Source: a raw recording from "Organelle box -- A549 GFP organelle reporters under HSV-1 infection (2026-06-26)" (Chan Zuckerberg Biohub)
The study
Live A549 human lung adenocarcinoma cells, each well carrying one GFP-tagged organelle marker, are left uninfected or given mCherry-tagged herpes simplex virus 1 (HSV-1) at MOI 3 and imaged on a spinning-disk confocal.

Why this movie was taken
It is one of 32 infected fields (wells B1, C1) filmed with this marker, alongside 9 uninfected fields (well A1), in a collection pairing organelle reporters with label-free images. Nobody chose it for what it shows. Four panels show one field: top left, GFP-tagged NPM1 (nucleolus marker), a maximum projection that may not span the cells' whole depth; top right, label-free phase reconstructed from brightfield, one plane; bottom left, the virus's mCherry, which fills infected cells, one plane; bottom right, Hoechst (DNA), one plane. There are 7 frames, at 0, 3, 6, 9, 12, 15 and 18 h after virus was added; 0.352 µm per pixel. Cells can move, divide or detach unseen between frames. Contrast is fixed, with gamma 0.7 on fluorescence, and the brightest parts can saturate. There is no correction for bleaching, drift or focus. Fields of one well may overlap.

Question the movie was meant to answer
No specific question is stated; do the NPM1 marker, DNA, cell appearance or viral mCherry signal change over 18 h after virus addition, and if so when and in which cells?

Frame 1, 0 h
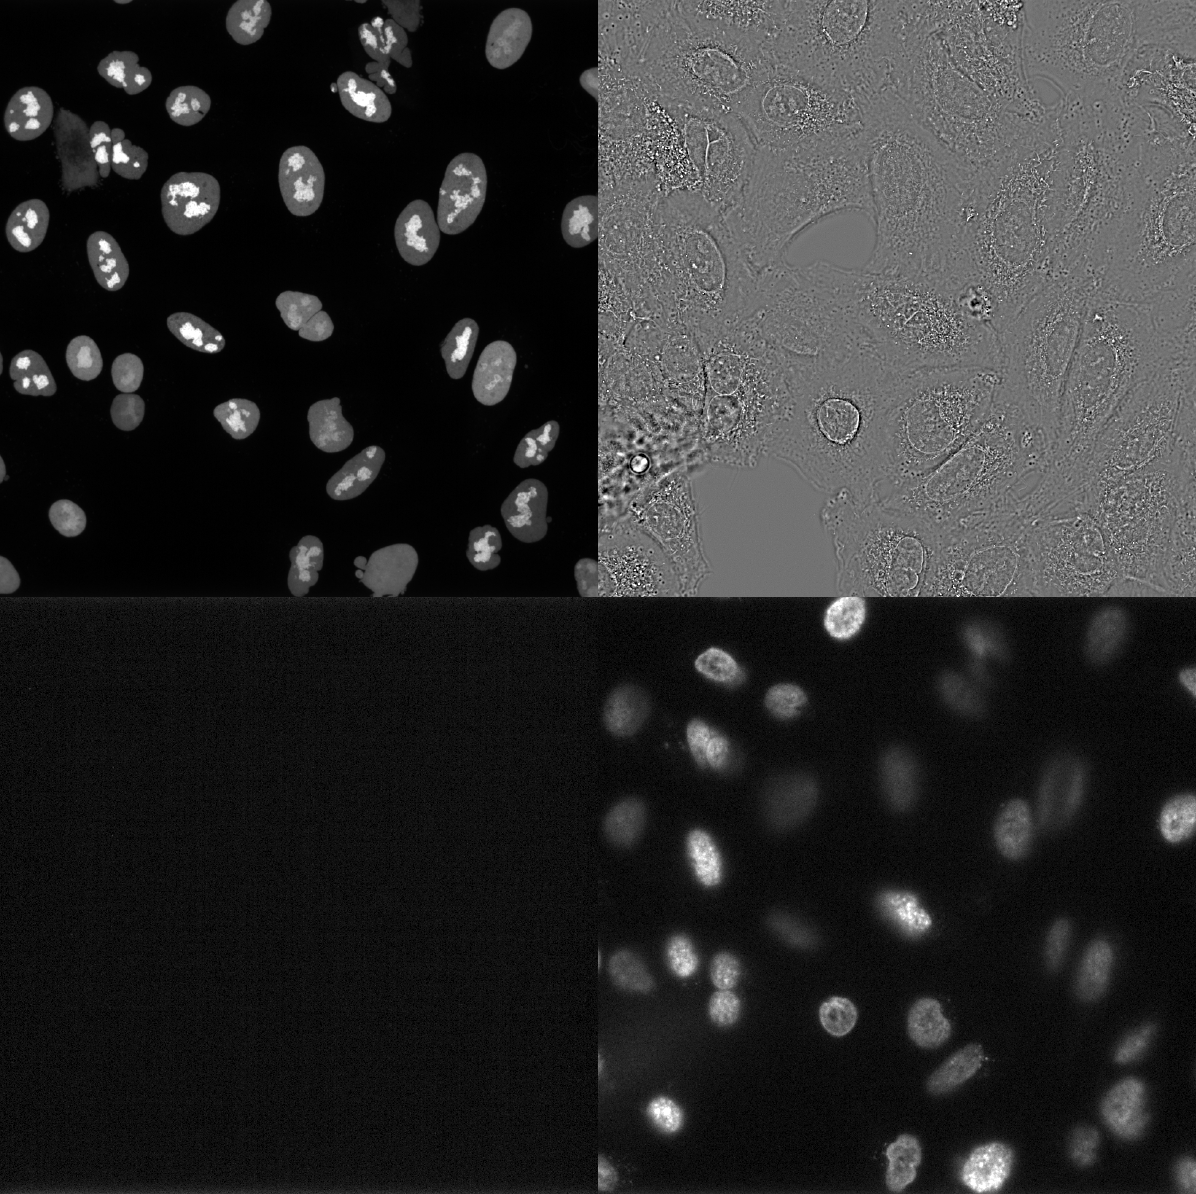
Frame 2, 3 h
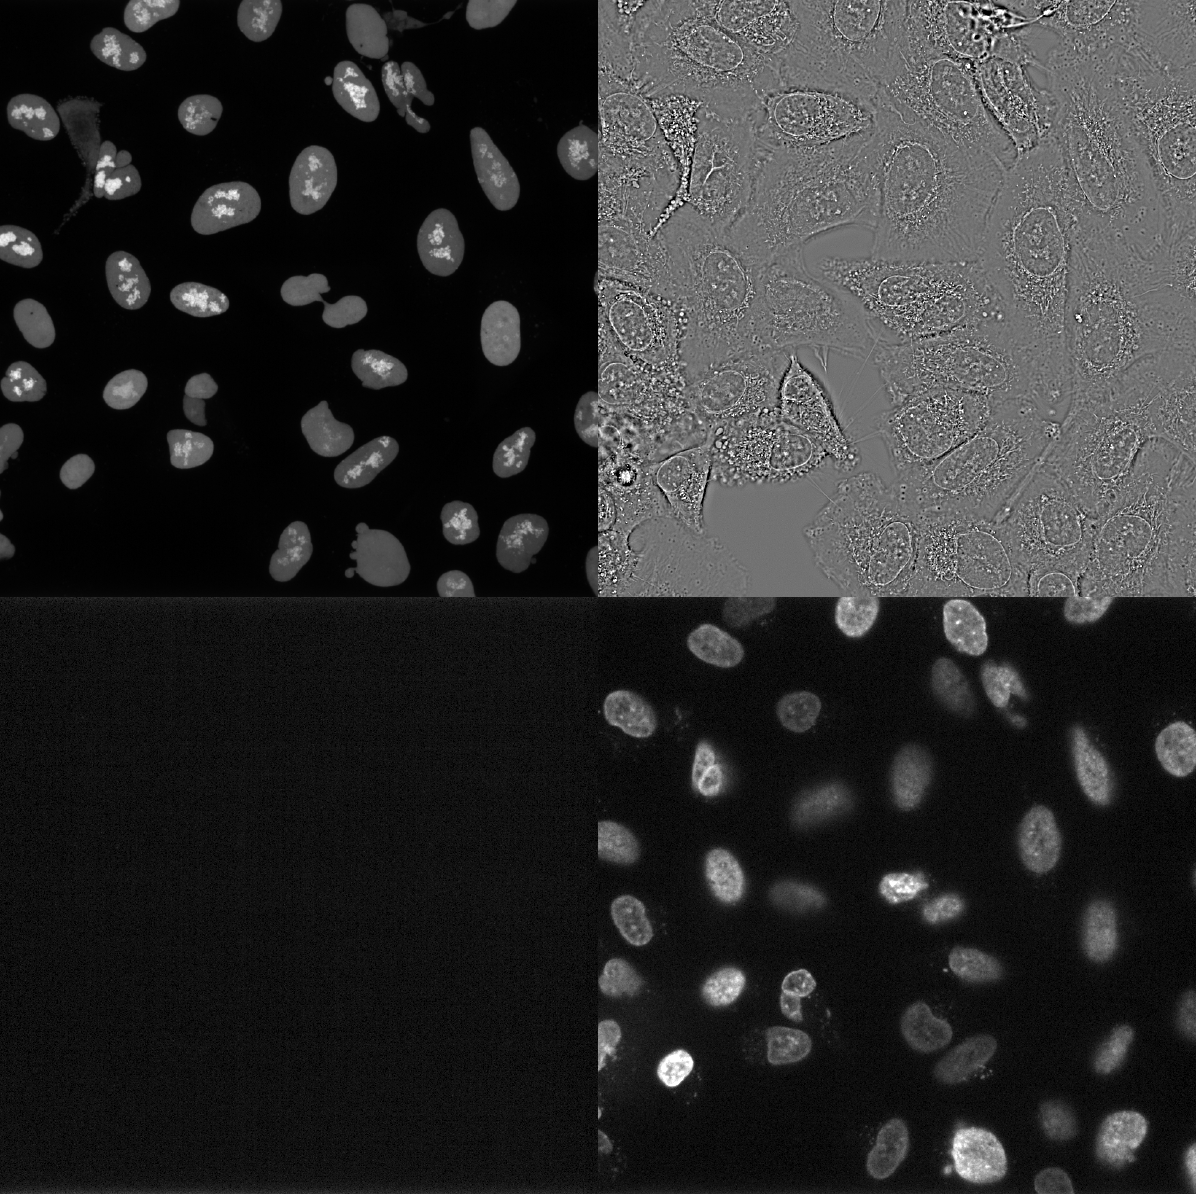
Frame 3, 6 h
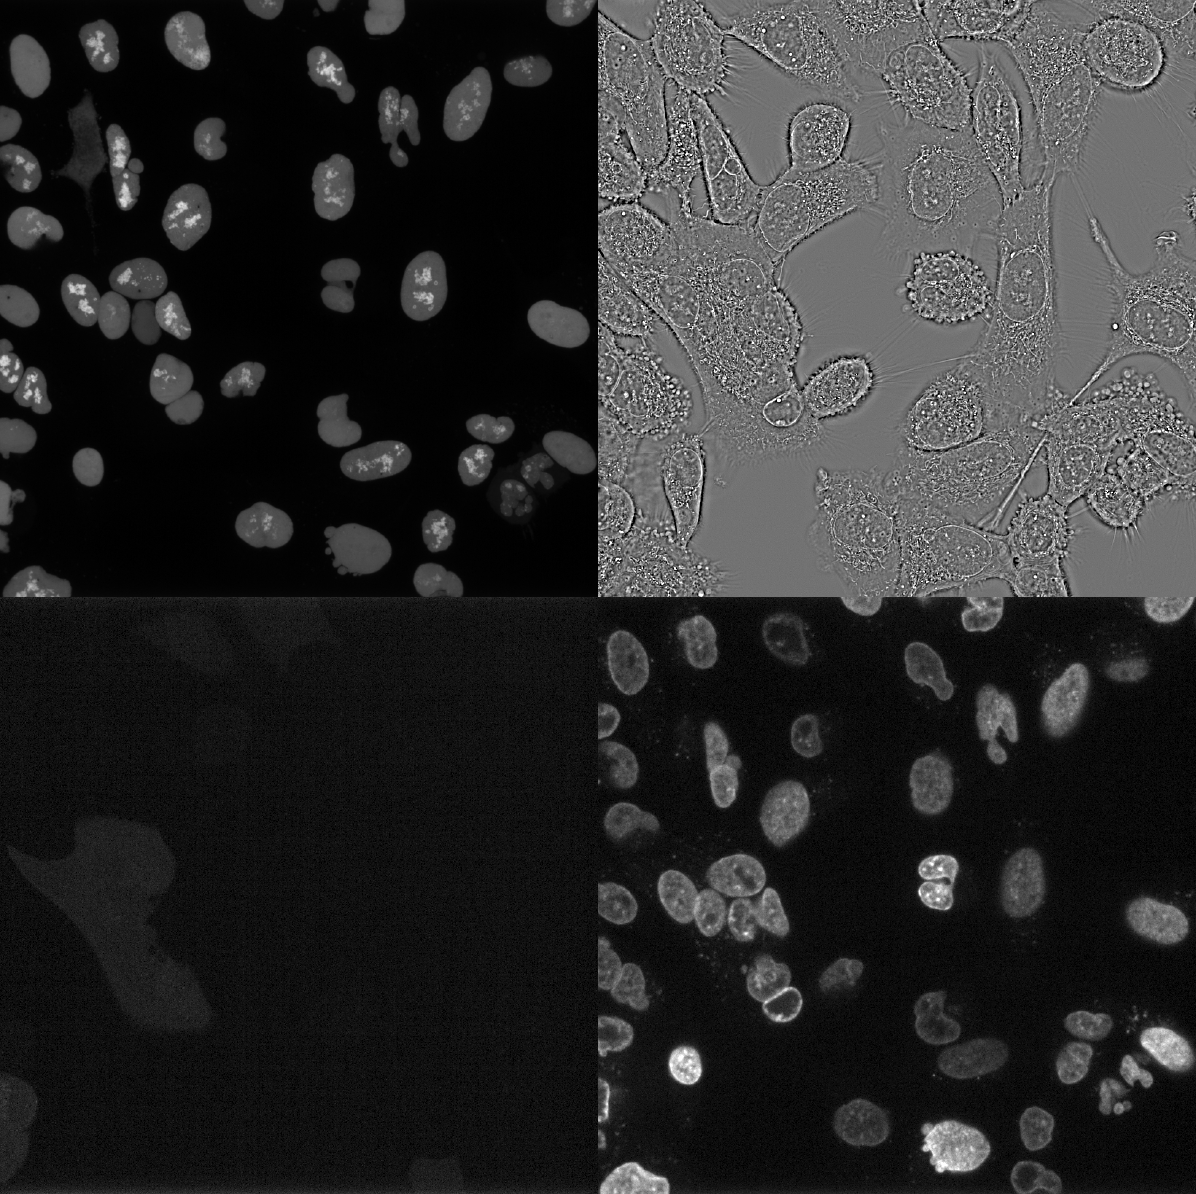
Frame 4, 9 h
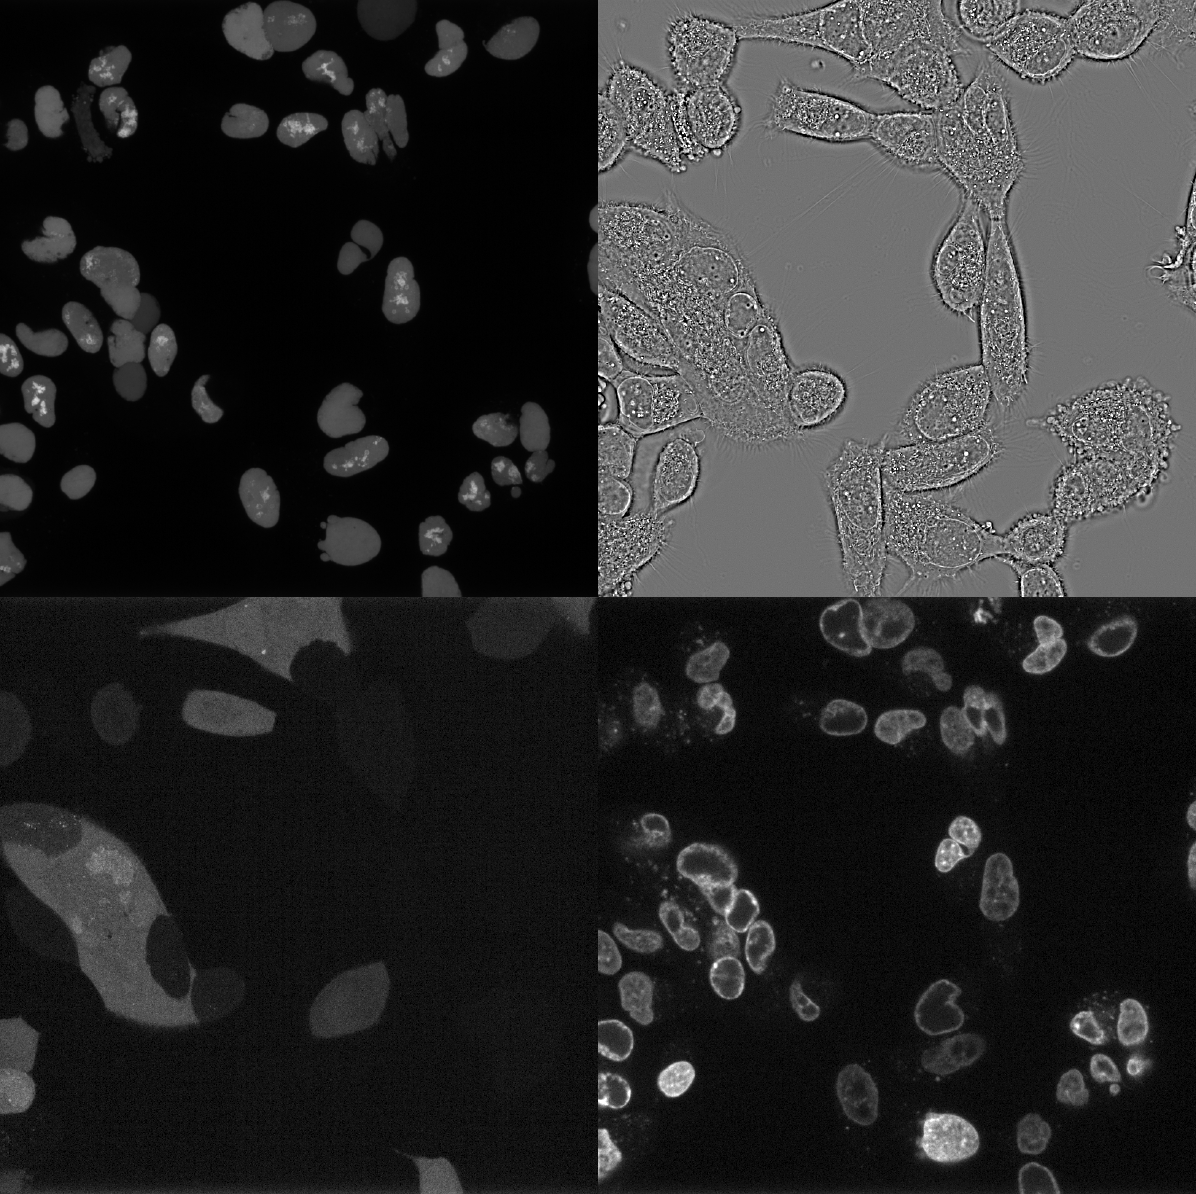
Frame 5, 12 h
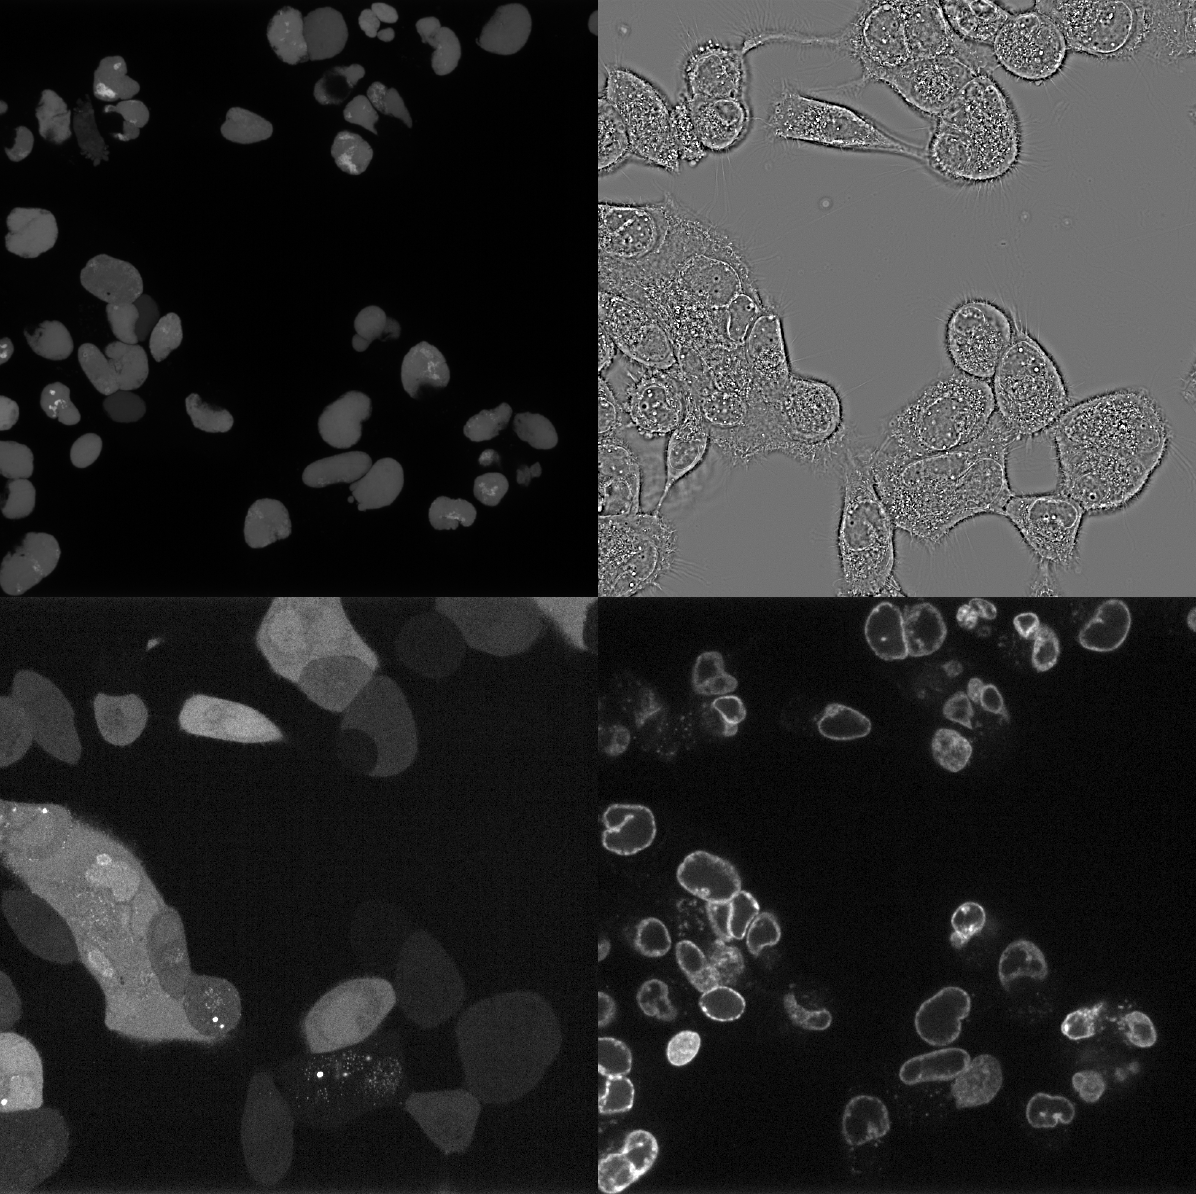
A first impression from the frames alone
NPM1 loosens from nucleoli by 3 h, before mCherry or chromatin rims are detectable. Seen: solid, bright nucleoli at 0 h become dimmer and granular by 3 h with no mCherry above background. The earlier measurement gave about a quarter less nucleolar contrast, against 5-7% in uninfected wells. Known: UL24 alone can relocalise NPM1 (PMC3019417), and NPM1 localisation responds to rRNA synthesis. Inference: an incoming or very early viral activity probably alters nucleoli before replication compartments occupy the nucleus. The change reaches nearly all cells at once, whereas mCherry later appears over many hours, so NPM1 may be a more uniform early infection readout than the reporter.

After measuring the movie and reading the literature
Nucleoli fray within three hours of herpes infection
By the frame three hours after herpes virus is added, before its red reporter can be seen, 40 of 46 tracked nuclei had lost more of their nucleolar NPM1 signal than almost any uninfected nucleus did, and many of their nucleoli had become grainy and broken up.

No mock or inactivated inoculum was filmed, so what follows shows a difference between infected and uninfected wells, not proof of viral cause; with three fields against three (two wells against one), the exact field-level p is only 0.1.

NPM1 normally concentrates in the outer, ribosome-assembling layer of the nucleolus. In infected A549 wells, nuclei that held solid bright bodies at 0 h hold dimmer, often grainy, broken-up clumps at 3 h, while uninfected nucleoli stay smooth. Nucleolar excess fell to 0.67 in each infected field and to 0.89-0.93 in controls. Of 46 tracked infected nuclei, 40 fell below the controls' 5th percentile, against 2 of 38 controls. Marked graininess was less general, 23 of 43.

Artefacts fare badly: edge sharpness is constant though it responds to blur, blur smooths nucleoli, dimming leaves contrast unchanged, and unsaturated nuclei show the loss. A projection that missed nucleoli selectively cannot be excluded without the stacks.

No nucleus was mCherry-positive at 3 h (0 of 103), against 92 of 96 at 18 h. That explains why most cells change, but not that 3 h precedes viral expression: with another reporter virus, ICP0 fluorescence appears at 2-3 h. Loss did not significantly predict later mCherry in 21 or 17 chained nuclei, so its value as an infection readout is unproven. The claim relative to chromatin rims is also weak, since the single-plane rim index already exceeds controls at 3 h.

Two results change the biology. Median nucleoplasmic NPM1 does not rise, and mean projected nuclear GFP falls about a fifth; release into nucleoplasm is not demonstrated. And infected wells are already grainier at '0 h'. In 13 pairs matched for that starting state, infected nuclei still lost more in 12.

The record has no paper. HSV-1 dispersal of B23, and UL24's role, are known. The nearest timed paper, fixed HeLa at MOI 5, says B23.1 is not markedly affected until after 8-14 h. What remains new is a partial loss by 3 h in living cells, not found in ten searches, though key papers were not openable. Host transcription shut-off by 3 h is a candidate driver, untested.

I put early viral activity at about 72%, inoculum effects 17%, a well difference 8%. Mock and inactivated inocula, imaged every 20-30 minutes with nascent-RNA labelling, would decide.

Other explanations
1. Inoculum effect without infection (soluble factors, medium change, handling), about 17%. For: no mock inoculum recorded; most cells shift together; roughness already at 0 h; loss does not significantly predict mCherry, and 13 of 15 chained cells still mCherry-negative at 9 h had kept 0.79 or less. Against: continuous progression to complete loss, and nearly all cells become positive. Not excluded.

2. Pre-existing well difference (density, clone mix, stress), about 8%. For: 0 h granularity and nuclear area differ; one control well. Against: within-cell comparison, two infected wells agree, 0 h excess and ratio match, and pairs matched at 0 h still differ in 12 of 13.

3. UL24-driven dispersal as the sole cause. For: UL24 is sufficient to relocalise B23 (PMC3019417). Against: median nucleoplasm does not brighten by 3 h. Untested: no UL24 mutant.

4. Fall in tagged NPM1 abundance instead of dissociation. For: mean projected nuclear GFP drops 21-23% with no nucleoplasmic gain. Against: texture changes too, which dimming does not produce. Full dispersal would predict roughly +10 to +32% nucleoplasm, but only under assumed thickness fractions, and a maximum projection is not a total. May contribute.

5. Focus, bleaching, saturation or projection, about 3%. Blur moves granularity the wrong way; dimming leaves ratio and granularity unchanged; edge sharpness is constant and responds to blur; unsaturated nuclei show it. A projection missing the nucleolar plane selectively in both infected wells is conceivable but cannot be tested without the stacks.

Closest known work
NEAREST: PMC2885023 (opened at passages): HSV-1 at MOI 5 in HeLa, fixed, endogenous B23.1. Same virus species and protein. Differs: B23.1 still outlines nucleoli at 7 h and is 'not markedly affected until after 8-14 h p.i.', citing comparable results from Calle et al. 2008 (not opened). Left as new: a partial, live-imaged loss by 3 h in A549 with GFP-NPM1. A partial dimming could be missed by qualitative fixed staining, so this extends, and need not contradict, that paper.

PMC3019417 (opened in full): HSV-1 redistributes B23; UL24 is involved and sufficient. The abstract gives no early time course.

PMC10535440 (opened at passages): restates UL24-driven nucleolin and B23 redistribution; cells fixed at 9 and 18 h.

PMC7948757 (opened at passages): live dual-reporter staging, ICP0 fluorescence at 2-3 h; the passages returned describe no nucleolar phenotype.

PMC8473234 (opened at passages): all three polymerases decline within the first few hours; Pol II drastic by 3 h; not nucleolar morphology.

PMC5722503 (opened at passages): Pol I inhibition lowers HSV-1 ICP0; not NPM1 morphology.

PMC4704560 (abstract only): NPM1 binds HSV-1 US11; no time course in the abstract.

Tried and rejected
Unmatched field medians agree in direction but mix bright and low-enrichment cells, so tracked nuclei were used. Focus, dimming, blur and saturation did not explain the effect. Per-cell links between NPM1 loss and Hoechst rim index (rho 0.04, n=33) or 3 h mCherry (no dynamic range) were null. Chaining nuclei to later mCherry gave n=21 at 9 h and n=17 at 12 h, with no significant correlation: underpowered, and automatic matches were not checked by eye. The reader's suggestion that NPM1 is a more uniform infection readout than mCherry is therefore not validated per cell. Perinuclear GFP sat near the display floor, too quantised to test export. Low-enrichment nuclei (2-6 per infected field) were too few to judge. Guessed paper ids in checks were unavailable; a check gave no match.

